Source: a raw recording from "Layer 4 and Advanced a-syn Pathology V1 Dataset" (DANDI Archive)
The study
Alpha-synuclein preformed fibrils, which seed Lewy-like aggregates, were injected into mouse primary visual cortex (V1). Neuronal calcium was then imaged there in living mice, in layer 4 at 3-6 months after injection and, in another line, at a later stage.

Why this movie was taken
It is one of many runs collected to follow neuronal activity, and was not chosen for what it shows. It is a spontaneous activity run (spont01) in Scnn1a-Cre:GCaMP8s mouse 1095, 5 months after injection; the file does not say whether fibrils or control. Two-photon imaging shows GCaMP8s, targeted mainly to layer 4 excitatory neurons; it brightens when they fire and does not label aggregates. Left: fluorescence, fixed contrast. Right: same field, dF/F above each pixel's 30th percentile in this clip, 0% black to +66% white; fine speckle is noise, embossed edges are tissue motion. The clip is 59.6 s, 150 frames, from raw frames 2113-2712 of 3000 (10 Hz), 4 averaged per frame (0.4 s). Frames were rigidly aligned, resized and smoothed; no bleaching correction is stated. Averaging blurs fast events. Spatial scale is not recorded; the picture may be rotated or mirrored.

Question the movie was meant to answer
What spontaneous activity, if any, do the labelled V1 neurons show in this minute, and how is it distributed across cells and time?

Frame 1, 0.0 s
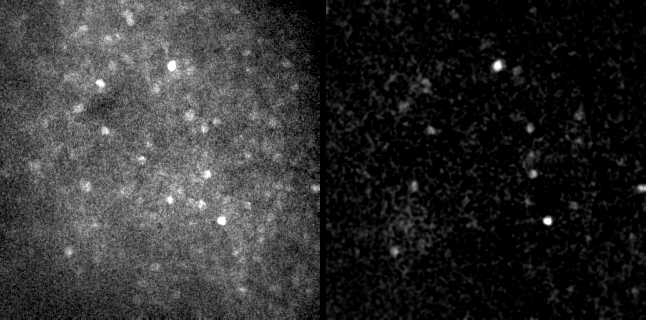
The living tissue here is mouse V1, where Scnn1a-Cre places GCaMP8s mainly in layer 4 excitatory neurons. In healthy cortex these cells receive visual thalamic input and excite one another and the layers above, while unlabelled inhibitory interneurons limit their firing. Spikes open voltage-gated calcium channels, and the calcium that enters brightens GCaMP8s until pumps and buffers clear it. Small round somata stand out from a hazy background that is probably neuropil and out-of-focus cells, and the dark patch beside one bright soma is probably a blood vessel.

The run asks how the network fires spontaneously. Synuclein aggregates could disturb synapses and excitability, but this mouse's treatment is unknown and aggregates are unlabelled, so the movie cannot test that alone.

At this moment activity is sparse. Two somata, and a third at the field's edge, are well above their own baselines, and several others are weakly raised, while most of the labelled population stays near baseline. The clip starts mid-recording, so these cells may have begun firing earlier. Other somata are bright in raw fluorescence yet show little dF/F, so their brightness probably reflects strong expression or steadily high calcium rather than a new burst. One frame cannot show whether the active cells are synchronized.

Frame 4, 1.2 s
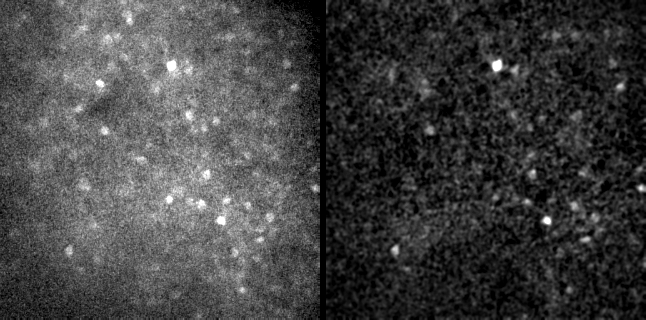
The population is becoming slightly more active, and different cells are changing on different schedules. The two strongest somata stay high throughout. Because GCaMP8s signals usually decay within about a second, they are probably still firing repeatedly rather than showing the tail of one burst, although the plateau could be partly display saturation.

Other neurons join in turn. One soma below and to the side of the lower strong cell rises by 0.4 s and stays up; a few neighbours and a separate cell near the field's edge become clear by 1.2 s. Meanwhile a mid-field soma that was weakly raised at the start fades. This staggering argues against one tightly synchronous burst.

dF/F also climbs weakly between somata, with fluorescence above the dark level rising about 10% almost evenly across the field, even over the presumed vessel, while the cells keep their positions. Shared input reaching many axons and dendrites, in and out of the plane, could produce such a rise, as spontaneous cortical activity often does, but a change in overall recording brightness could too, and would lift the faintest cells with it.

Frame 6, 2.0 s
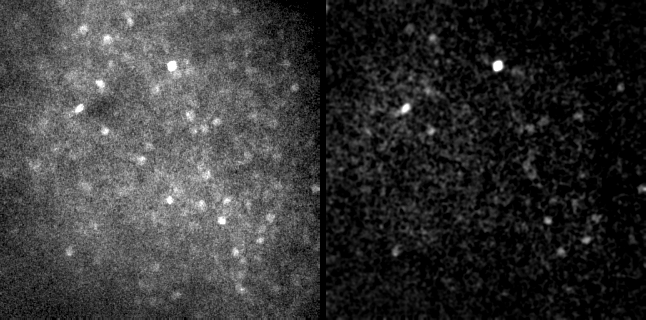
The population is handing activity from one set of neurons to another instead of building into a shared burst. A soma beside the presumed vessel, faintly raised at 1.6 s, becomes one of the strongest responders by 2.0 s. Such a jump within one or two frames fits a fresh burst of spikes. Its signal trails faintly to one side, possibly into a proximal dendrite.

Meanwhile the lower strong cell dims steadily, as do the soma near the lower edge and several in the lower cluster. Their spiking has probably slowed or stopped, letting pumps and buffers clear calcium. The upper strong cell remains at the display ceiling, so it is probably still firing.

The diffuse signal between somata, still raised at 1.6 s, falls by about 7% at 2.0 s, but the region around the newly active cell stays roughly 5% above the rest of the field. The cells have not moved, so this uneven drop suggests that neuropil input persists locally there while it wanes elsewhere.

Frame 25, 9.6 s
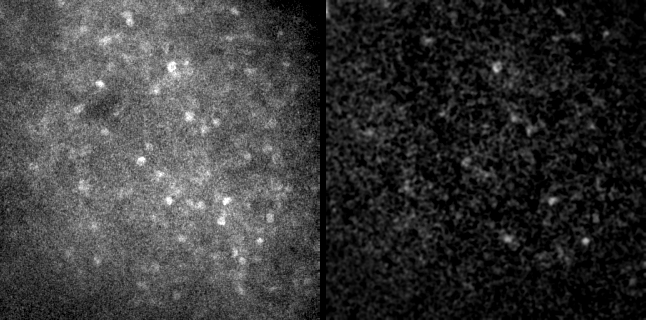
The network moves into a quieter, still asynchronous state as its strongest bursts end and weaker ones appear elsewhere. The upper strong cell stays at the display ceiling at 3.2 s but is much dimmer by 4.4 s, so its sustained firing has probably slowed sharply. It remains weakly raised afterward and recovers slightly by 9.6 s as a ring, consistent with GCaMP8s being largely excluded from the nucleus. The cell beside the presumed vessel had mostly decayed by 3.2 s, supporting a brief burst, while a neighbour across the vessel rose and then faded more slowly.

Around 8.4 s several central and lower somata are modestly raised together, and some have faded by 9.6 s. Shared input is possible, but so few cells could also overlap by chance. One lower-cluster neuron, strongest at about 5-6 s, is up again at 9.6 s, suggesting repeated firing.

Diffuse dF/F stays raised until 6.0 s without many strong somata, drops by about 10% across the whole field within one 0.4 s frame at 6.4 s, and has partly returned by 7.2 s. It may reflect subthreshold or out-of-plane input, but so even a step could also be a change in overall recording brightness.

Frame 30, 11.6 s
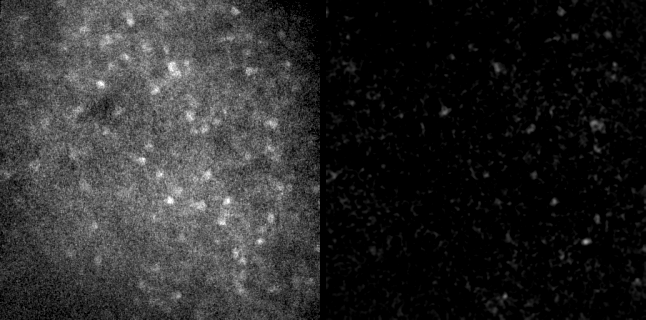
The labelled population has a brief, weak rise in activity, then falls to a low, patchy state. At 10.0-10.4 s the upper strong cell brightens again and a pair of mid-field somata strengthens as diffuse dF/F rises, so shared excitatory input may be reaching local processes while only a few cells fire strongly. A soma near the upper edge is bright at 10.0 s and weaker by 10.4 s, fitting a short burst.

The diffuse signal then falls about 10% across the whole field in one frame, at 10.8 s, while the mid-field pair lingers until 11.2 s. The drop is nearly proportional everywhere and the cells keep their positions, so loss of field-wide input or a change in recording brightness fits better than a sideways tissue shift; either lowers every soma's apparent response. A faint spot beside the vessel at 11.6 s lasts only a single frame and is weak evidence of firing.

One lower-cluster neuron, nearly lost at 10.8 s, is bright again at 11.2-11.6 s. It rises while the field stays low, so renewed spiking is probable.

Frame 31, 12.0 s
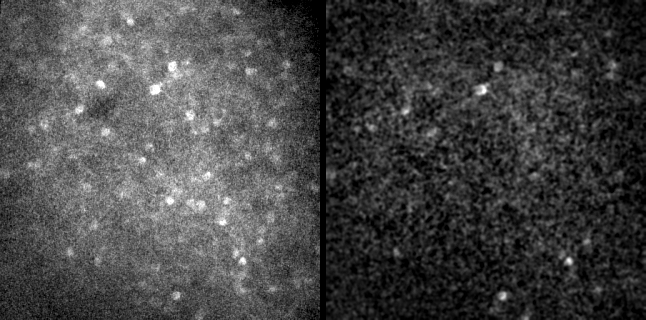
New neurons begin to respond as diffuse signal returns to the whole field. One upper-field soma is now far above its own baseline. It is not the earlier strong cell but a neighbour nearer the presumed vessel; the earlier strong cell lies just beyond it and is only weakly raised. Two somata near the lower edge are also well up, and one of them had begun to rise at 11.6 s. All three gain more than the surrounding field does, so they are probably firing, and their close onsets leave shared input possible without showing synchrony.

The lower-cluster neuron bright at 11.6 s has dropped relative to its surroundings, as expected when spiking slows and calcium is cleared.

Diffuse fluorescence rises about 16% in one frame, over the vessel as well as the tissue, and slightly more around the upper-field cells than in the lower field. Renewed neuropil input could do this, though a change in recording brightness may carry much of it. The cell pattern does not move, so little here points to the plane being displaced and returning.

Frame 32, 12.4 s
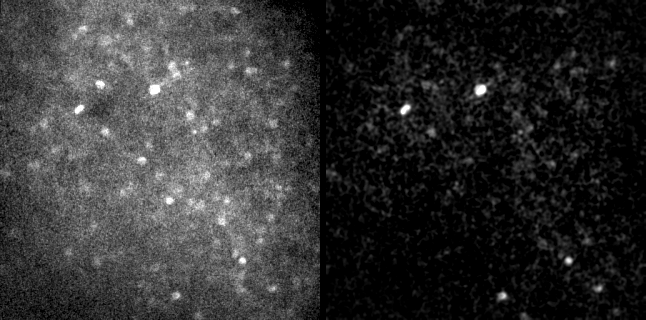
Two neurons strengthen while the surrounding signal quiets, so activity becomes concentrated in a handful of cells. The soma on the vessel's outer flank, only modestly raised at 12.0 s, reaches the display ceiling by 12.4 s; this is the same cell that burst at 2.0 s, so it fires in separate episodes about ten seconds apart. The upper-field soma nearer the vessel changes from a patchy, partly bright profile to a filled bright one. Both also brighten in raw fluorescence, and rises this large within one frame probably reflect new spikes adding calcium faster than it is cleared. The flank cell's elongated signal could include a proximal dendrite or a touching neighbour.

The two lower-edge somata stay raised and another near them becomes clearer, while the strong cell of the opening seconds, just above the upper pair's brighter member, fades.

Diffuse dF/F drops about 9%, evenly across the field and without any visible shift of the cells. Input to the neuropil may have waned, or overall recording brightness may have fallen. The strongest somata rise against this drop, which makes their firing more secure.

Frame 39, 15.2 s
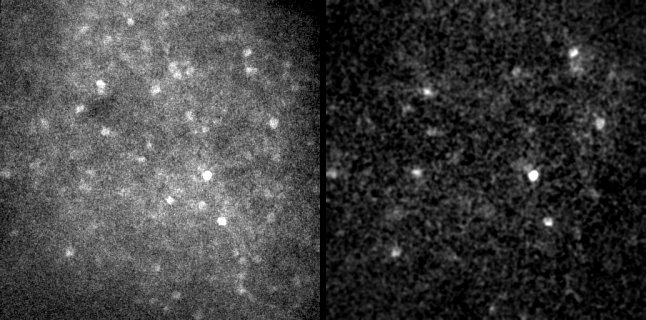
The network passes activity to a new set of neurons, then recruits several more as diffuse signal returns. The upper-field soma nearer the vessel and the vessel-flank cell stay high through 12.8 s. By 14.4 s the upper soma is weak while the flank cell is still about half bright, and both are low by 15.6 s or before. Declines spread over two seconds or more suggest slowing spike trains rather than clearance after one burst.

As these two begin to dim, two central somata rise together by 13.2 s and then diverge. One fades by 14.4 s, fitting a brief burst, while the other climbs to the display ceiling and stays there at 15.2 s, so it is probably firing repeatedly. The lower-edge somata gradually lose their signal.

Diffuse dF/F is very low at 13.6-14.4 s, then rises. Between 14.8 and 15.2 s three widely separated somata, near the upper edge, at the side and in the lower cluster (the lower strong cell of the opening seconds), jump within the same frame, which suggests shared input. The signal beside the vessel is centred just below a steadily bright soma, too far off to be that soma displaced, so it is probably a dim touching neuron or process that has become active.

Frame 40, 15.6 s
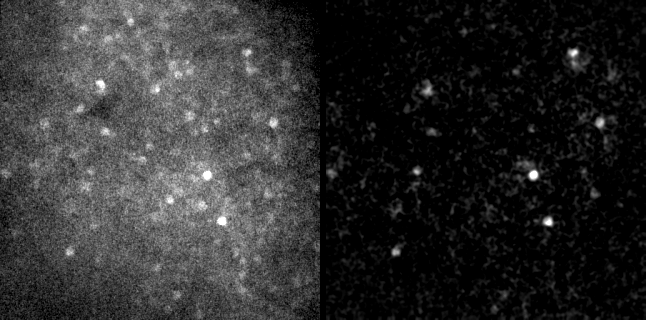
The newly recruited neurons hold their calcium while the diffuse signal around them collapses, leaving a sparse set of active cells. The central soma remains at the display ceiling, and the lower-cluster neuron strengthens slightly; both are probably still spiking. The cells near the upper edge and at the side stay raised, so their jump at 15.2 s was a real response. A lower-field soma on the opposite side of the field from them also holds its signal, and against the falling background it is still gaining.

Diffuse dF/F falls about 9% almost everywhere within 0.4 s, by nearly the same proportion in tissue and over the presumed vessel. Shared input to the neuropil may have ended, with somatic calcium outlasting it, or overall recording brightness may have dropped. The cells keep their places, so a sideways shift of the tissue is not needed.

Beside the vessel, the signal spreads from the dim touching neuron or process onto the steadily bright soma itself. Both have probably gained calcium, with the dim neighbour still the more strongly raised.

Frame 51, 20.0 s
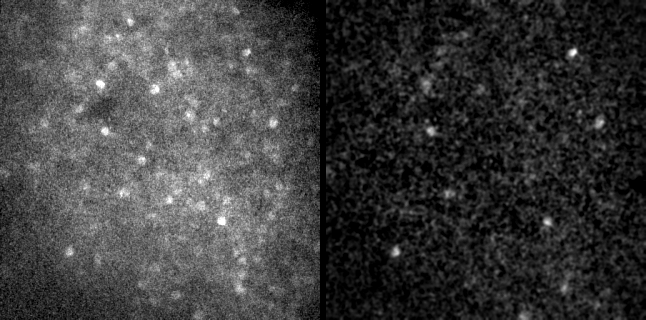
The active group stays engaged for about two more seconds, then its members decline at different rates. The central soma and lower-cluster neuron remain at or near the display ceiling through 17.6 s, so repeated firing probably continues. The side cell strengthens by 16.4 s, while two somata between the central and lower-cluster cells rise and then largely fade by 17.2 s, fitting brief bursts. The steadily bright soma beside the vessel strengthens at 17.2-17.6 s while the dim touching neighbour below it stays raised, so two adjacent sources are probably active there.

By 18.4 s diffuse dF/F has fallen about 8% across the field, which makes every cell look weaker at once. Against that background the central cell decays over roughly two seconds and is faint by 19.6 s, but the upper-edge, side and lower-cluster cells stay clearly raised throughout. Their firing has probably slowed rather than stopped, so the group does not shut down together.

At 20.0 s diffuse signal returns in one step and lifts these cells again in part. A lower-field soma and one across the vessel gain more than the field does, probably from new spikes.

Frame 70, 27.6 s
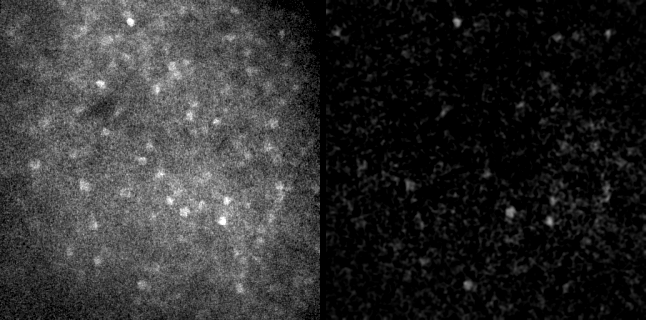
Activity is first led by two strongly responding neurons, then passes back to an earlier pair before spreading into weaker, shifting responses. The steadily bright soma beside the presumed vessel and the lower-cluster neuron are both at or near the display ceiling at 21.2-22.4 s, so each is probably firing without a matching rise in the surrounding neuropil. The vessel-side response is now compact and fills the soma. The pair then diverges: the vessel-side cell is near baseline by 24.0 s, whereas the lower-cluster neuron declines gradually and is still weakly raised at 27.6 s, perhaps through slowing spike trains.

At 22.8-24.0 s the upper-edge and side cells that had joined at 15.2 s climb again together to near the ceiling, then fade by about 26 s. Their repeated pairing across the field makes shared drive plausible. A soma beyond the lower cluster peaks at 24.0 s but is gone by 25.2 s, and one near the side edge is bright at 26.0-26.4 s but faint by 27.6 s, fitting brief bursts.

Diffuse signal returns at 25.2-26.4 s without strong widespread somatic firing, then falls. From 26.4 s it is about 5% stronger in the lower field than elsewhere, so neuropil input there is probably regional.

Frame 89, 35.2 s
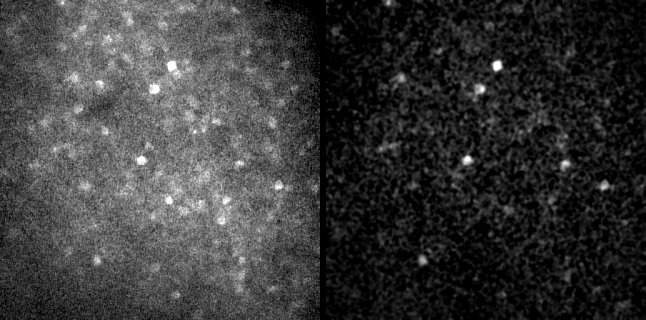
The network passes from a small lower-cluster burst into a wider group of active neurons spread across the field. A central soma is bright at 28.8 s and gone by 30.0 s, fitting a brief burst. One lower-cluster neuron is raised at 28.8 s, and its close neighbour reaches the display ceiling by 30.0 s. The first fades by 32.0 s, while the neighbour stays at the ceiling through 32.0 s and declines to near baseline by 35.2 s, probably as repeated spiking slows and calcium clears.

The next group builds in steps: a side-edge cell is raised by 32.8 s and two upper-field somata weakly by 34.0 s. The upper of these, the strong cell of the opening seconds, jumps to the display ceiling by 34.4 s, before its partner nearer the vessel strengthens at 34.8 s. By 35.2 s mid-field, side and lower somata have joined. Shared excitation could recruit these separated cells, but their staggered onsets argue against a single synchronous burst.

Diffuse dF/F is high at 32.8 s with few strong somata, is lowest at 34.0-34.4 s just as the upper cell bursts, and partly returns by 35.2 s. It therefore poorly predicts somatic firing.

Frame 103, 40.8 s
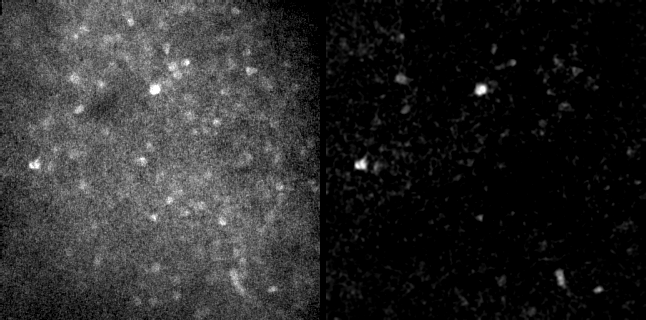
The broad group breaks up within about two seconds, and firing ends up concentrated in two separated neurons. The mid-field soma is near baseline by 36.0 s. The upper-field soma farther from the presumed vessel is still raised then, faint by 37.2 s and lost soon after, fitting calcium clearance as its firing slows. A lower-field cell jumps up at 36.0 s and fades over about a second, while a side cell dips, peaks again at 37.2 s and fades, suggesting renewed spikes.

The upper-field soma nearer the vessel also dips at 36.0 s, recovers by 37.2 s and stays raised, reaching the display ceiling at 40.8 s, so it is probably firing repeatedly. A cell at the vessel-side edge, faint at 40.0 s, climbs steeply over the next two frames to become one of the brightest by 40.8 s, fitting a new burst.

Diffuse dF/F is raised at 38.0-38.8 s, then declines in steps, with the vessel-side upper field least affected. The resting cell pattern also changes slightly from about 37 s, so a small change of plane is possible here. It may explain the elongated signal that builds slowly near the lower edge, possibly a process, though slow calcium entry into it would look similar.

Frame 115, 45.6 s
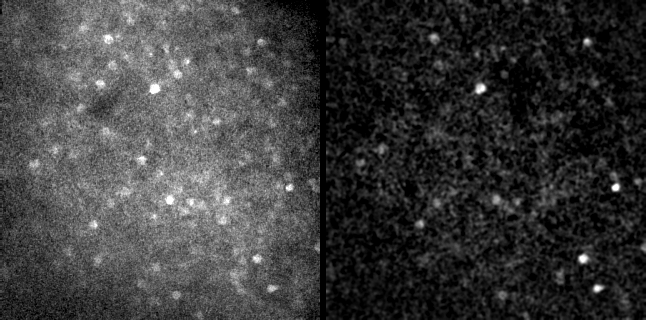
The network's firing moves from two separated neurons to a staggered, wider set. The upper-field soma near the vessel stays at or near the display ceiling for nearly five seconds, so it is probably firing repeatedly. The vessel-side edge cell peaks at 41.6 s, is much dimmer by 42.4 s and fades further, fitting calcium clearance after a burst.

A lower-field soma appears at 42.4 s, peaks at 43.2 s, dips, and peaks again at 44.8 s, suggesting two spike bursts. Its lower-edge neighbour strengthens at 43.2 s but dims when this cell peaks again, so the two are not in lockstep. Of two touching side-edge somata, one is already raised at 42.4 s, about a second before the other jumps up at 43.6-44.0 s; the first then fades as the second reaches the ceiling. Upper-field cells also take turns, and a central pair responds modestly at 44.8 s.

Diffuse dF/F is lowest at 41.2-42.0 s, steps up by about 9% across the field at 42.4 s and then recovers gradually. The elongated lower-edge signal weakens from about 42 s, which fits a small return of the plane or calcium clearing from a process.

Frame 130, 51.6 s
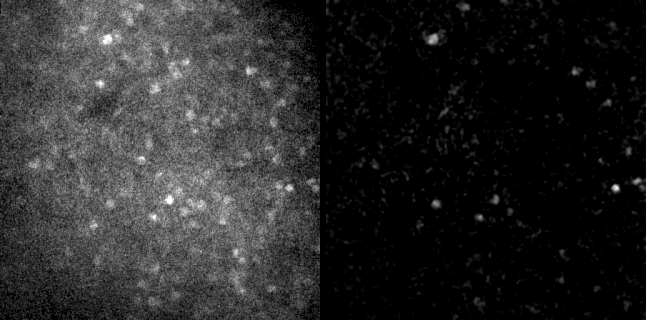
The population's strongest firing winds down cell by cell, and one persistently active neuron bridges to a new group. The upper-field soma near the vessel dims from near the display ceiling at 45.6 s to faint by 48.8 s; decay over about three seconds suggests a slowing spike train rather than clearance after one burst. The lower-field cell fades faster, and its lower-edge neighbour dips and then recovers by 48.8 s, probably with renewed spikes. The side-edge cell stays bright throughout, so it is probably firing repeatedly.

A central soma strengthens at 48.8-49.6 s, and another joins at 49.6 s. Both fade by 50.4 s, when an upper-field soma with a touching neighbour jumps up and two cells toward the side edge are also raised. This handover again argues against one population-wide burst.

By 51.6 s diffuse dF/F has collapsed by about 8% across the field. Two lower-central somata stand out, having begun to rise at 51.2 s, before the collapse. They hold their signal against the falling background, so modest calcium entry is likely, and most other cells dim in step with the field.

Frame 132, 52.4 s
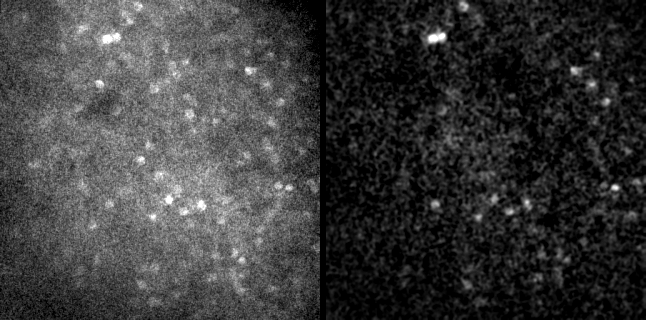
Two touching upper-field neurons are high together again as weaker activity returns around them. The brighter one stays raised from the burst noted at 50.4 s, keeping a nearly steady level relative to its surroundings, while its neighbour, faint at 51.6 s, climbs through 52.0 s, and both reach the display ceiling by 52.4 s. New spikes are therefore most secure in the neighbour; the first cell's final brightening largely follows the field. Shared input or mutual excitation could link them, but fluorescence spilling between touching cells may exaggerate their coupling.

A lower-cluster neuron brightens by 52.4 s in both raw fluorescence and dF/F, fitting a separate, smaller burst. The side-edge cell stays high, though it declines slightly against the rising field, and several somata near it strengthen modestly.

Diffuse dF/F rebuilds in two steps, about 12% in all. The rise covers the whole field, presumed vessel included, and is a few percent stronger in its centre, so neuropil input there may have increased beyond any change in recording brightness. The lower-central somata persist through this change, making real calcium elevation somewhat likelier than at 51.6 s.

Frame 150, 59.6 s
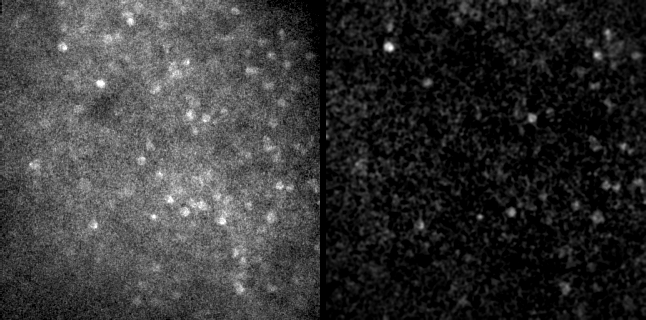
The network ends the minute as it has run throughout: small sets of neurons take over from one another, with no population-wide burst in the sampled frames. The touching upper-field pair stays raised at 53.6 s, weakens by 54.8 s and is faint by 55.2 s, fitting clearance after both slow their firing. At 57.6 s only the neighbour brightens again, while its partner stays weak, so the two can also fire apart.

By 54.8 s a lower-field soma and two near the side edge are strongly raised, and an isolated upper-field soma begins to rise. That soma and a small lower-cluster neuron peak at about 56.0 s. The isolated cell dims, then brightens again by 59.6 s in both raw fluorescence and dF/F, suggesting a second burst; the lower-cluster neuron only fades. An upper-edge soma is brightest at 57.2 s. The persistent side-edge cell dips, recovers by 57.2 s and is weak by 59.6 s, so its firing probably varies rather than staying constant.

These responses peak with little diffuse dF/F, so local recurrent or cell-specific input is plausible. Its weak return at 57.2 s accompanies several modest side-field responses, where shared input could contribute. A central soma emerges at the end.

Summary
Layer 4 excitatory neurons in V1 normally integrate thalamic and recurrent input under inhibitory control. Their spikes admit calcium, which brightens GCaMP8s until it is cleared. Here the labelled cells are active in small, changing sets. Two strong somata lead at 0.0-1.2 s, then a cell beside the presumed vessel joins at 2.0 s as one of them dims; that vessel-side cell bursts again at 12.4 s with a different upper-field soma. Three distant cells jump together at 15.2 s. The central and lower-cluster neurons stay high through 17.6 s; the central cell then fades while the others decline more slowly. Two neurons dominate at 21-22 s, the upper-edge and side cells return at 23-24 s, and a wider group builds stepwise to 35.2 s, then breaks up. Firing narrows to two distant cells at 40.8 s, one remaining high for nearly five seconds. Touching upper-field neurons peak together at 52.4 s, and other small sets follow until 59.6 s. Diffuse signal repeatedly steps up and down by about 8-16% across nearly the whole field while the cells stay in place, so it reflects field-wide neuropil and out-of-plane signal, recording brightness, or both, more than tissue shifts.

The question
The movie answers this partly. It clearly shows spontaneous somatic calcium activity that is sparse, spatially scattered and mostly staggered, with no burst shared by most labelled cells. Separated somata are strongly raised at 0.0, 15.6 and 40.8 s while most others stay near baseline, and the leading cells differ. Some return: the lower-cluster soma is strong at 0.0 and again at 15.6 s, and the upper strong cell at 0.0 and again at 34.4 s. Weak responses are less secure because field-wide brightness steps raise or lower every cell's apparent dF/F at once. Averaging to 0.4 s hides spike timing, and a 30th-percentile baseline could hide steady firing. Unknown treatment and unlabelled aggregates prevent any conclusion about synuclein.

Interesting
1. Some neurons hold calcium high for seconds while others fade within about one. This could reflect prolonged firing, different cell types or slow calcium clearance. I am confident of the difference, not its cause. Fast imaging with cell-attached recording would separate these.

2. Diffuse dF/F often changes without matching somatic activity: at 40.8 s two somata are bright while it is low. Its steps are nearly proportional everywhere, even over the vessel, and similar one-frame steps occur in other spontaneous runs of this dataset. In anaesthetized mouse cortex, neuropil calcium follows the local field potential (PMC9950142), so network-wide input is possible, but unstable brightness is not excluded and my confidence is low. Local excesses of about 5%, as in the lower field at 26.4-28.8 s, are better candidates for regional neuropil activity. A calcium-insensitive red marker, alongside locomotion and pupil tracking, would test this.

3. Touching upper-field neurons peak together at 52.4 s but only one brightens again at 57.6 s, and a touching side-edge pair starts about a second apart at 42.4-44.0 s and then diverges. Neighbours may share input or connections only sometimes. Confidence is low, given few events and possible optical spillover. Demixed longer recordings compared with time-shuffled data, then paired recordings or single-cell photostimulation, would test coupling. Comparing fibril and control mice could show whether pathology alters it.

